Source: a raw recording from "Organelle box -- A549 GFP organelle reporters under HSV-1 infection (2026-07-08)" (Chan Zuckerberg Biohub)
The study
The archive films live A549 human lung adenocarcinoma cells, each well carrying one GFP-tagged organelle marker, either uninfected or infected with mCherry-tagged herpes simplex virus 1 (HSV-1) at MOI 3. For this marker there are 18 uninfected fields (wells A1, D1) and 32 infected fields (wells B1, C1).

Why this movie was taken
It is one uninfected control field, from well A1, for comparison with infected wells; it was not chosen for what it shows and may be uneventful. Top left: GFP-SEC61B, an endoplasmic reticulum marker (maximum projection, perhaps not spanning the cells' whole depth). Top right: label-free phase, one plane. Bottom left: the virus's mCherry channel, one plane; it would fill infected cells. Bottom right: Hoechst (DNA), one plane. Spinning-disk confocal, 0.351 µm per pixel. There are only 7 frames, at 0, 3, 6, 9, 12, 15 and 18 h after virus was added to the infected wells, so cells can move, divide or detach unseen between frames. Contrast is fixed, fluorescence is shown with gamma 0.7, and the brightest parts can saturate. Bleaching, drift and focus are not corrected.

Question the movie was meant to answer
Without virus, do the cells, their endoplasmic reticulum marker and their nuclei change over 18 h, and if so how?

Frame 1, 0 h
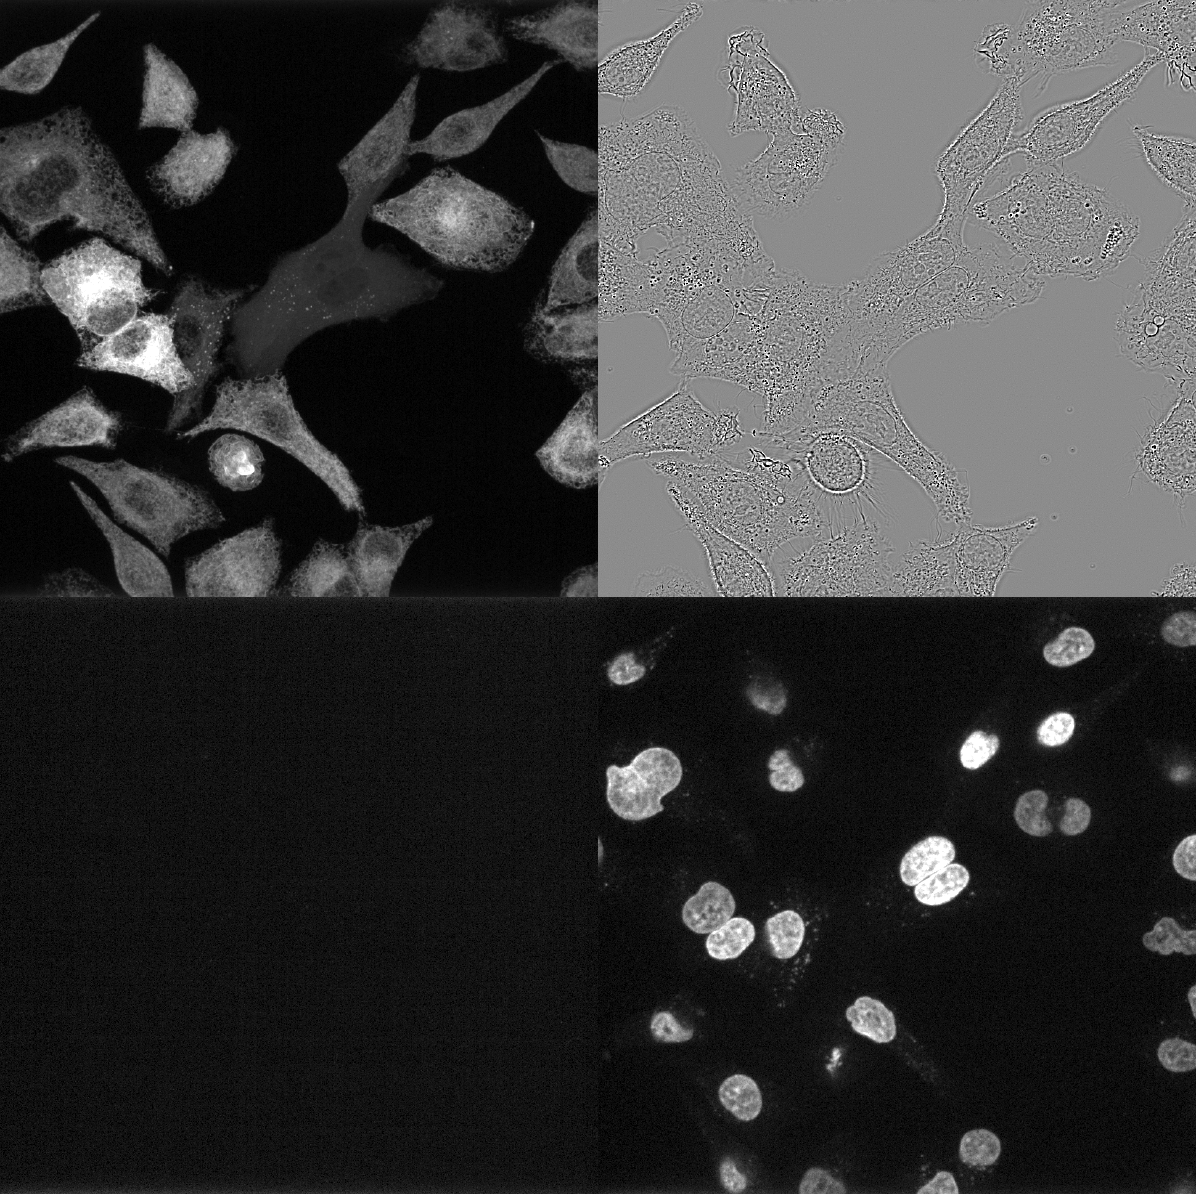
These A549 lung adenocarcinoma cells carry GFP on SEC61B, a tail-anchored subunit of the translocon through which new secretory and membrane proteins enter the endoplasmic reticulum (ER). The ER is one continuous membrane system, running from the nuclear envelope through dense perinuclear membrane to peripheral tubules that are constantly remodelled along microtubules. HSV-1 would draw on this system for its glycoproteins and disturb the nucleus, so this uninfected field asks what growth, migration and division do on their own over 18 h.

At 0 h most cells are spread and attached, with interphase nuclei and a lacy ER thinning toward their edges; the mCherry channel is empty, as expected. Marker level varies widely: two touching cells are very bright, while two large overlapping neighbours with apposed nuclei have only faint, diffuse signal with puncta, one about 1.5 times as bright as the other. That probably reflects unequal expression, so brightness alone does not measure ER amount. Another cell has two nuclear profiles flanking dense ER, suggesting a binucleate or deeply lobed nucleus.

One cell has rounded up, still tethered by retraction fibres, with chromatin compacted into a small irregular mass and no interphase nucleus. It is probably in mitosis, although its bright ER clump leaves early death possible; later frames may decide.

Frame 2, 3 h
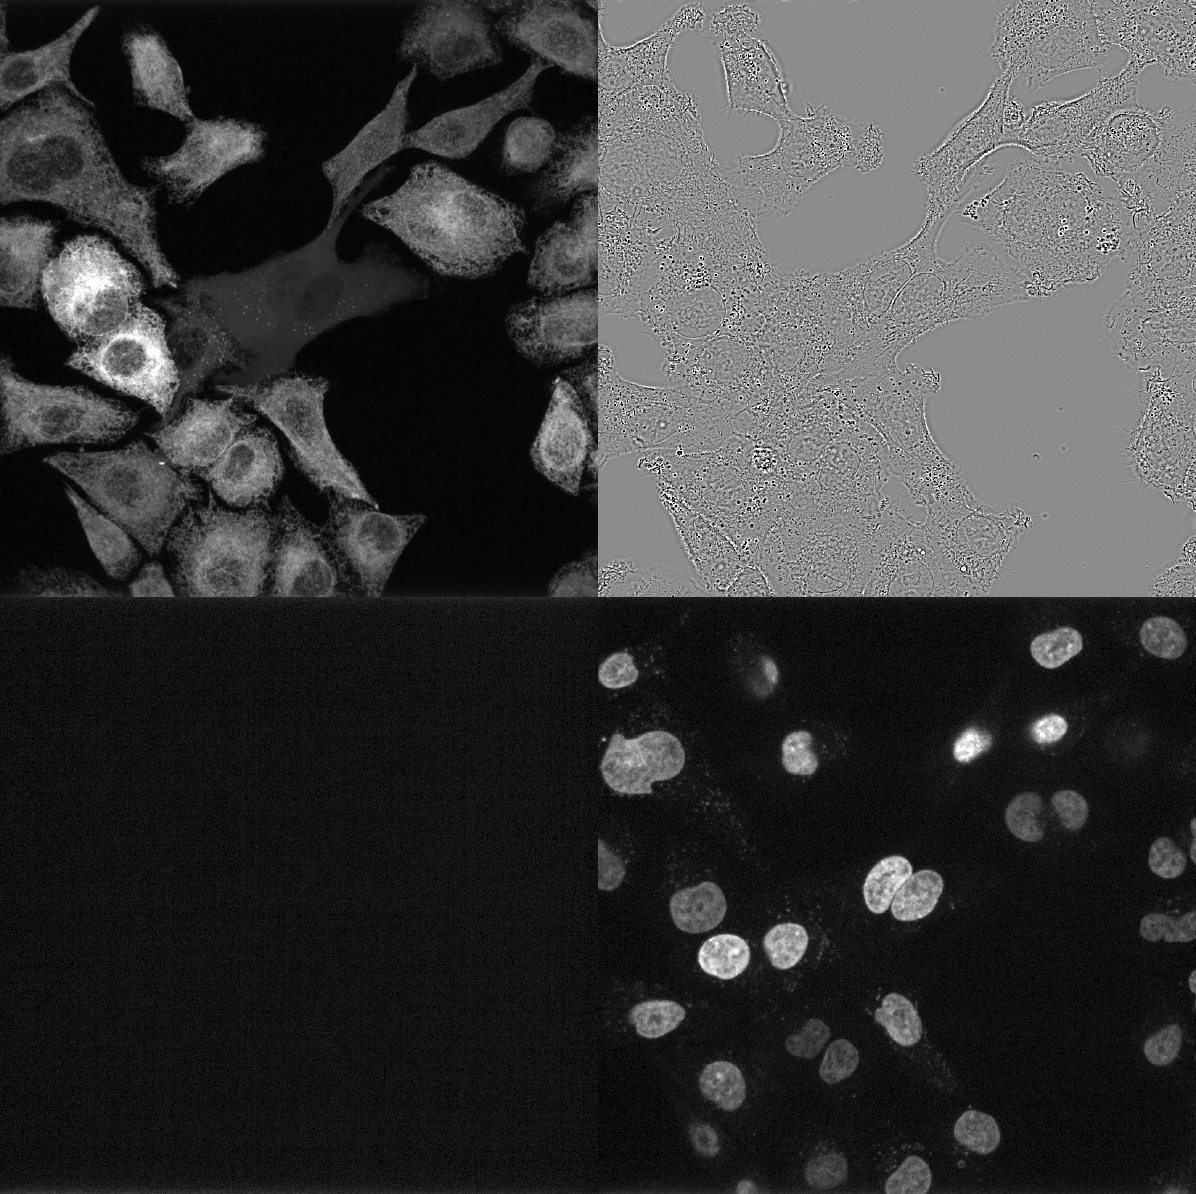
The rounded cell has very probably completed mitosis, which weakens the early-death reading: its place is now taken by two flattened, adjoining cells of similar size, each with an interphase nucleus inside reticular ER. Within 3 h, chromatin has decondensed, nuclear envelopes have presumably reformed from ER membrane, and the daughters have re-adhered; anaphase itself fell between frames. Their Hoechst signal is dim, but one optical plane reports local dye concentration and focus, so it does not measure their DNA content.

Other cells spread and migrate. The compact cell near the left edge has flattened, carrying its ER outward, and its nucleus has changed from a crescent to a smooth oval; lower tension or a changed tilt might explain that. The two faint-marker cells keep their different marker levels, and the border between them passes between the apposed nuclei, so these are probably overlapping cells. The pair of nuclei flanking dense ER also persists within one reticular ER. Hoechst has dimmed in several interphase nuclei, including ones that did not divide.

A rounded cell now sits near the upper right, its DNA too faint to stage. The mCherry channel remains empty.

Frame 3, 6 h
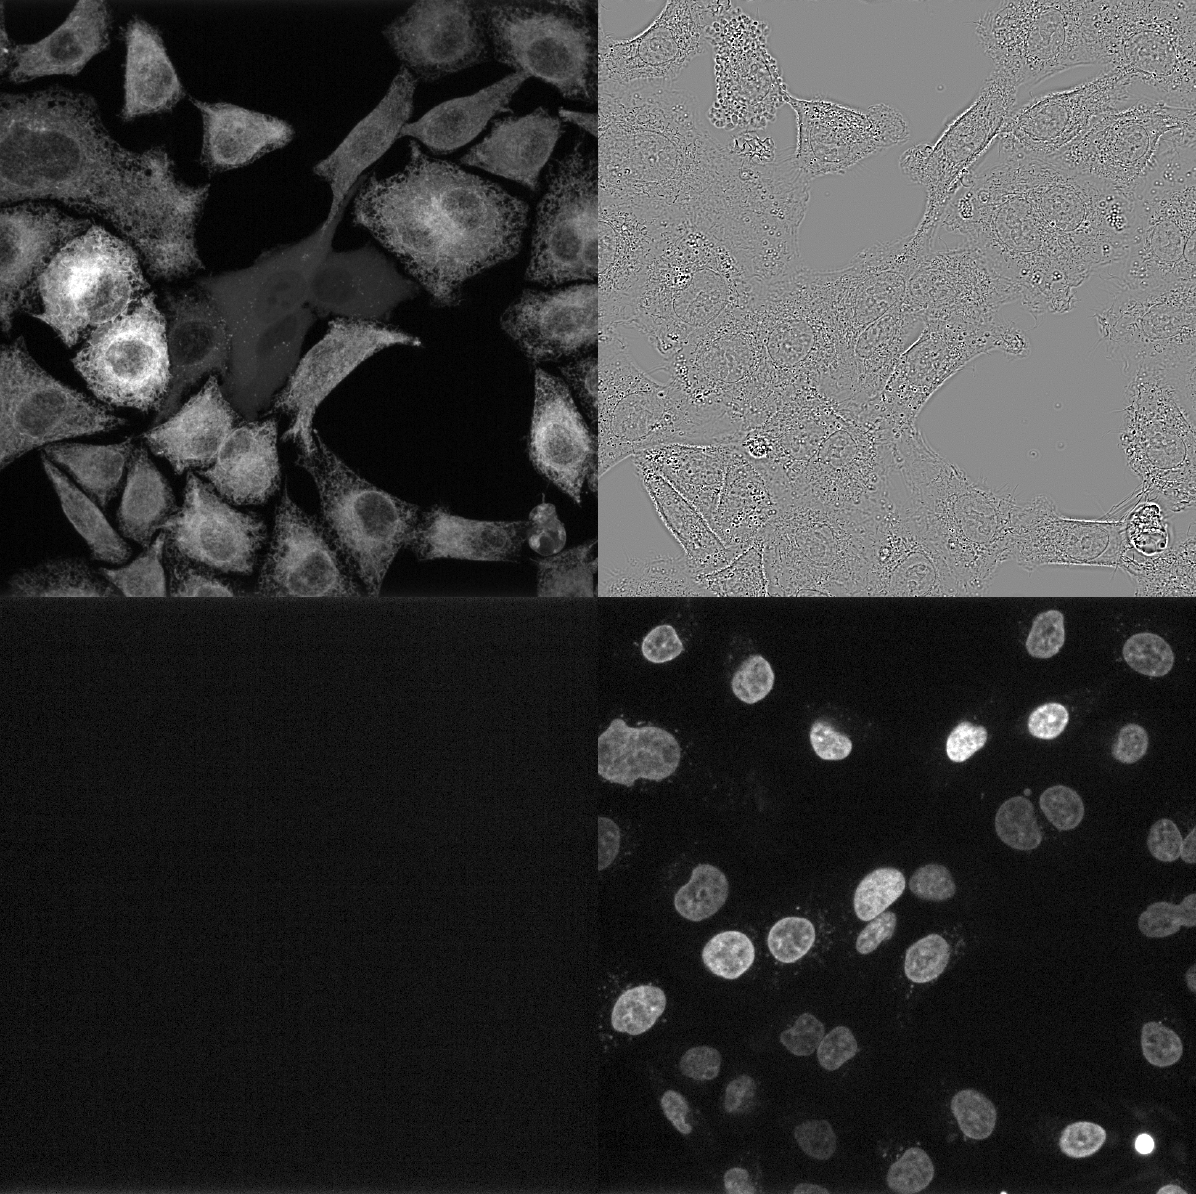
The uninfected culture keeps proliferating. Two divisions very probably passed between frames, because single nuclei have been replaced by pairs of smaller nuclei. In the lower-left group, one broad cell has become two narrow neighbours. In the faint-marker area, the dimmer of the two overlapping cells has been replaced by two cells that share its low SEC61B level and are now separated by a small gap, while its brighter neighbour keeps one large nucleus. Equal marker level in the two new cells is what sharing out of the mother's ER would give.

The rounded upper-right cell has re-spread with one interphase nucleus and no obvious sister, so its rounding cannot be called mitosis. Beside the lower central group, another cell has swung its elongated body round and extends a tip into open space. In the cell with nuclei flanking dense ER, a small separate Hoechst-stained body lies beside the pair, probably a micronucleus.

A small rounded body near the lower right has a saturated, compact Hoechst ball and compartmented SEC61B signal, probably a pyknotic, apoptotic cell. It was absent at 3 h, so where it died is unknown. With mCherry still empty, this looks like background death.

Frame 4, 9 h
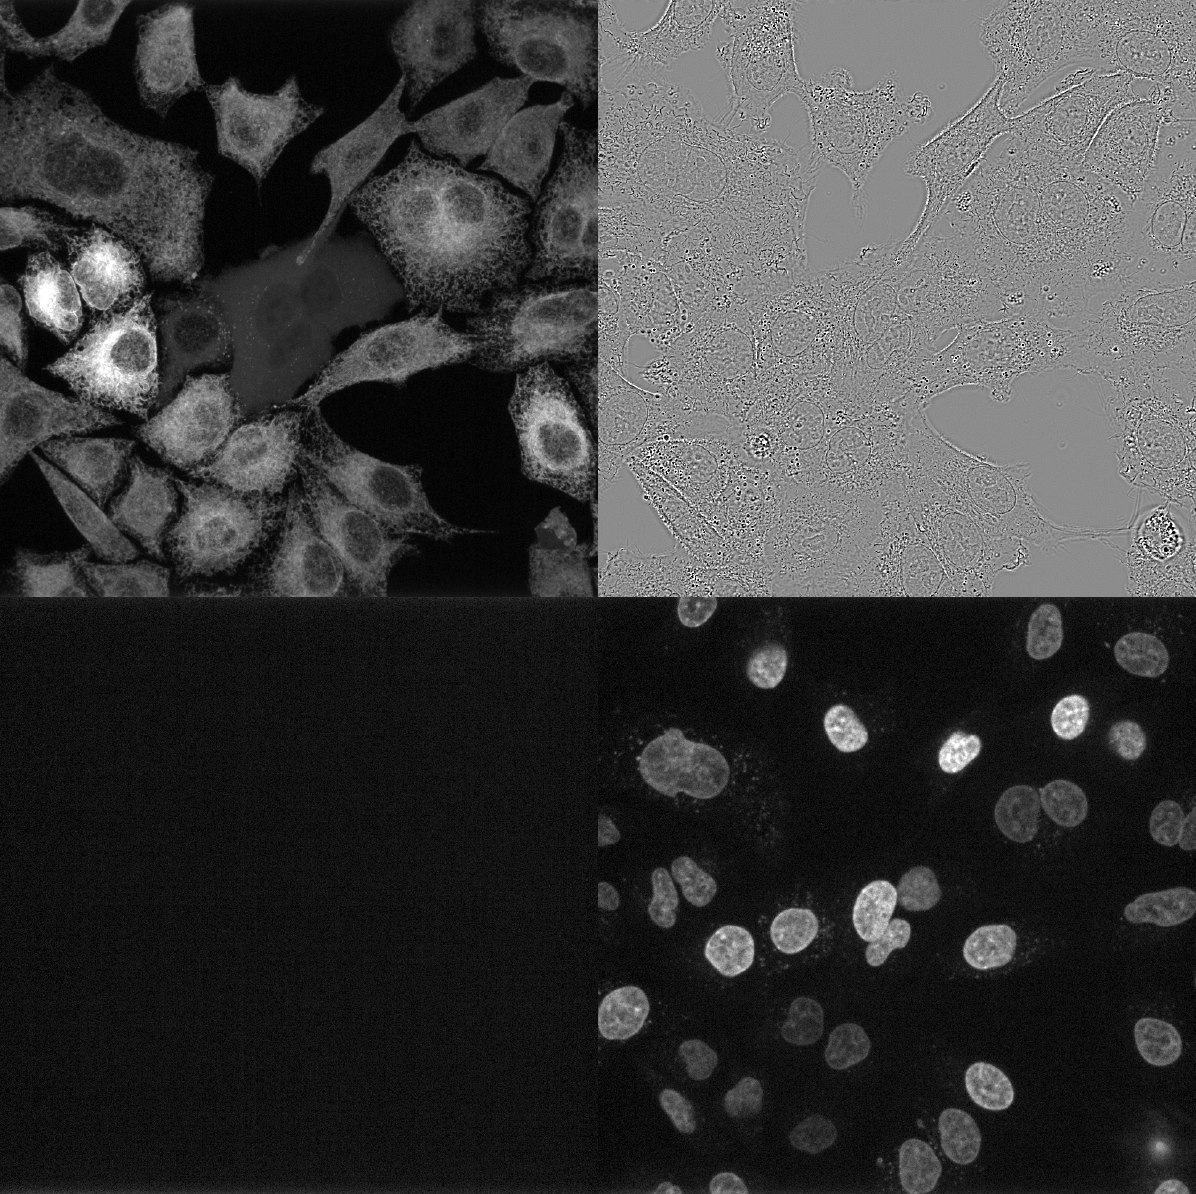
The brighter of the two strong SEC61B clusters has gained a cell. Where one marker-rich cell sat at 6 h there are now two smaller ones side by side, each with a narrow nucleus and dense ER, so that cell very probably divided between frames. Both daughters kept a strong signal, as expected when existing ER is shared out at division rather than rebuilt from nothing.

Meanwhile the elongated cell below the faint-marker area has advanced its nucleus and spread across the gap toward its right-hand neighbour. At the lower right, a cell has apparently withdrawn from beside the dying body, leaving a thin retraction fibre.

That body persists in phase, but its Hoechst ball is now a weak blur and its SEC61B signal has dimmed. Lifting out of focus could blur the DNA; loss of cell contents is also possible. The nuclei flanking shared dense ER remain paired, strengthening binucleation. mCherry stays empty.

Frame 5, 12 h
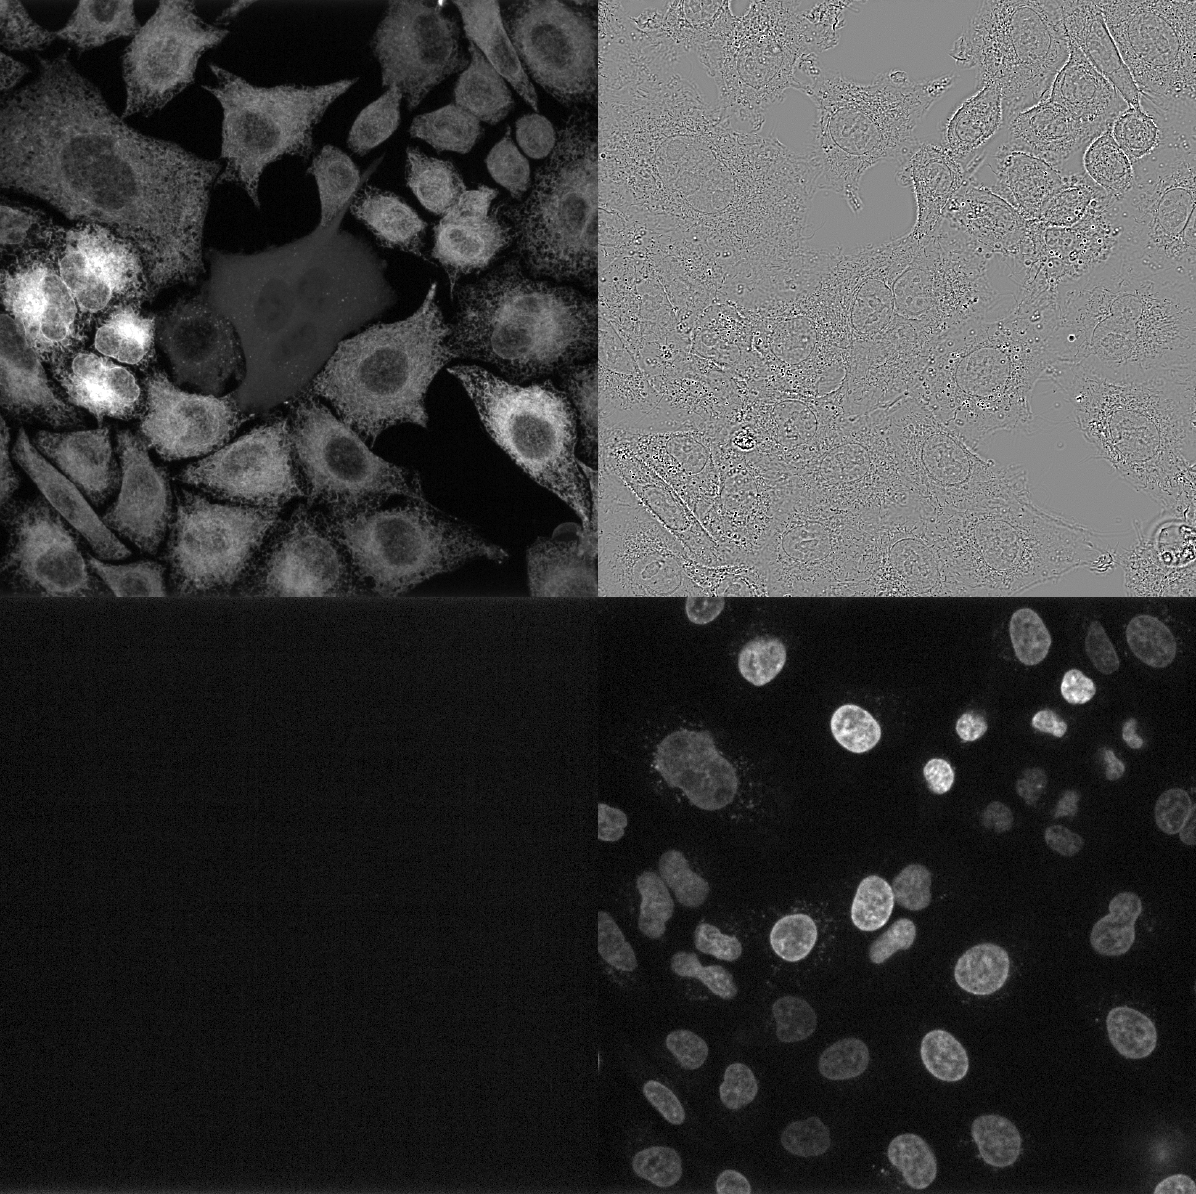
The uninfected culture goes through a burst of division. Pairs of small cells have replaced single cells in four places: the remaining large marker-rich cell, the elongated upper cell and two of its right-hand neighbours. All four probably divided between frames; neighbours that are clonal relatives could share similar cycle timing.

The cell with two nuclei flanking dense ER has also gone, replaced by about three small cells containing four small nuclei, one cell apparently holding two. That fits a binucleate cell entering mitosis with extra centrosomes, forming a multipolar spindle and incompletely cleaving. In other cancer lines most binucleate cells do enter mitosis, and some divide multipolarly (PMC3208627). Two overlapping cells dividing together remains possible. Either way, the ER is again reticular around each new nucleus.

These four nuclei are dim, like the nuclei they came from, while daughters of bright nuclei stay bright. Hoechst level therefore seems to follow each lineage's dye loading more than its recent division, with focus adding to the difference. Below the faint-marker area, the elongated cell has spread broadly. mCherry remains empty.

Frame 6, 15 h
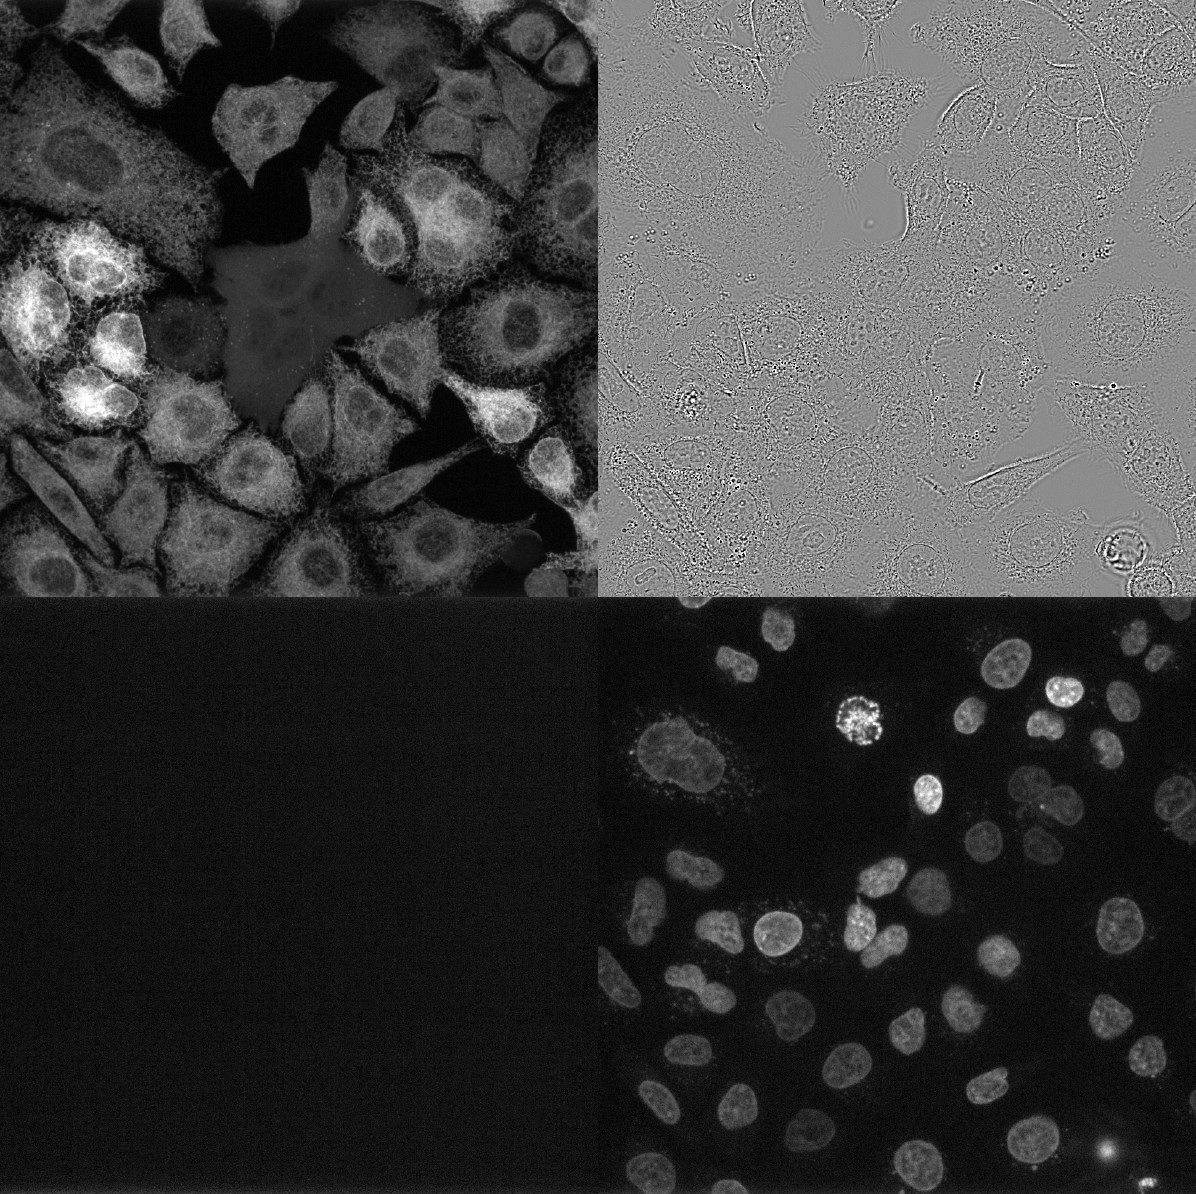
Division continues, and two cells are caught in it. The star-shaped upper cell, still attached, has chromatin condensed into bright clumps that trace a nearly round nucleus, with SEC61B strands crossing that region, so it is in late prophase or early prometaphase. A rounded cell at the lower edge, beside the dying body, holds a compact bar of chromatin and is probably in prometaphase or metaphase. Five other cells very probably divided between frames: the marker-rich cell on the right, the two below the faint-marker area, and one at each upper corner. Both marker-rich daughters stay bright, as expected if ER is inherited.

In the faint-marker area, the large bright nucleus has given two. A thin Hoechst-stained tail projects from one toward a short point on the other, probably a chromatin bridge from chromosomes that failed to separate cleanly.

The abnormal division now leaves one small mononucleate cell beside a broad cell with three nuclei in shared reticular ER, with small Hoechst-stained bodies among them. Cleavage was probably incomplete or a furrow regressed, which strengthens the earlier binucleate reading.

The dying body's Hoechst ball is bright again, so its fading was mainly focus, but its SEC61B signal has nearly gone; lost ER contents or lifting beyond the projected depth could explain that. mCherry remains empty.

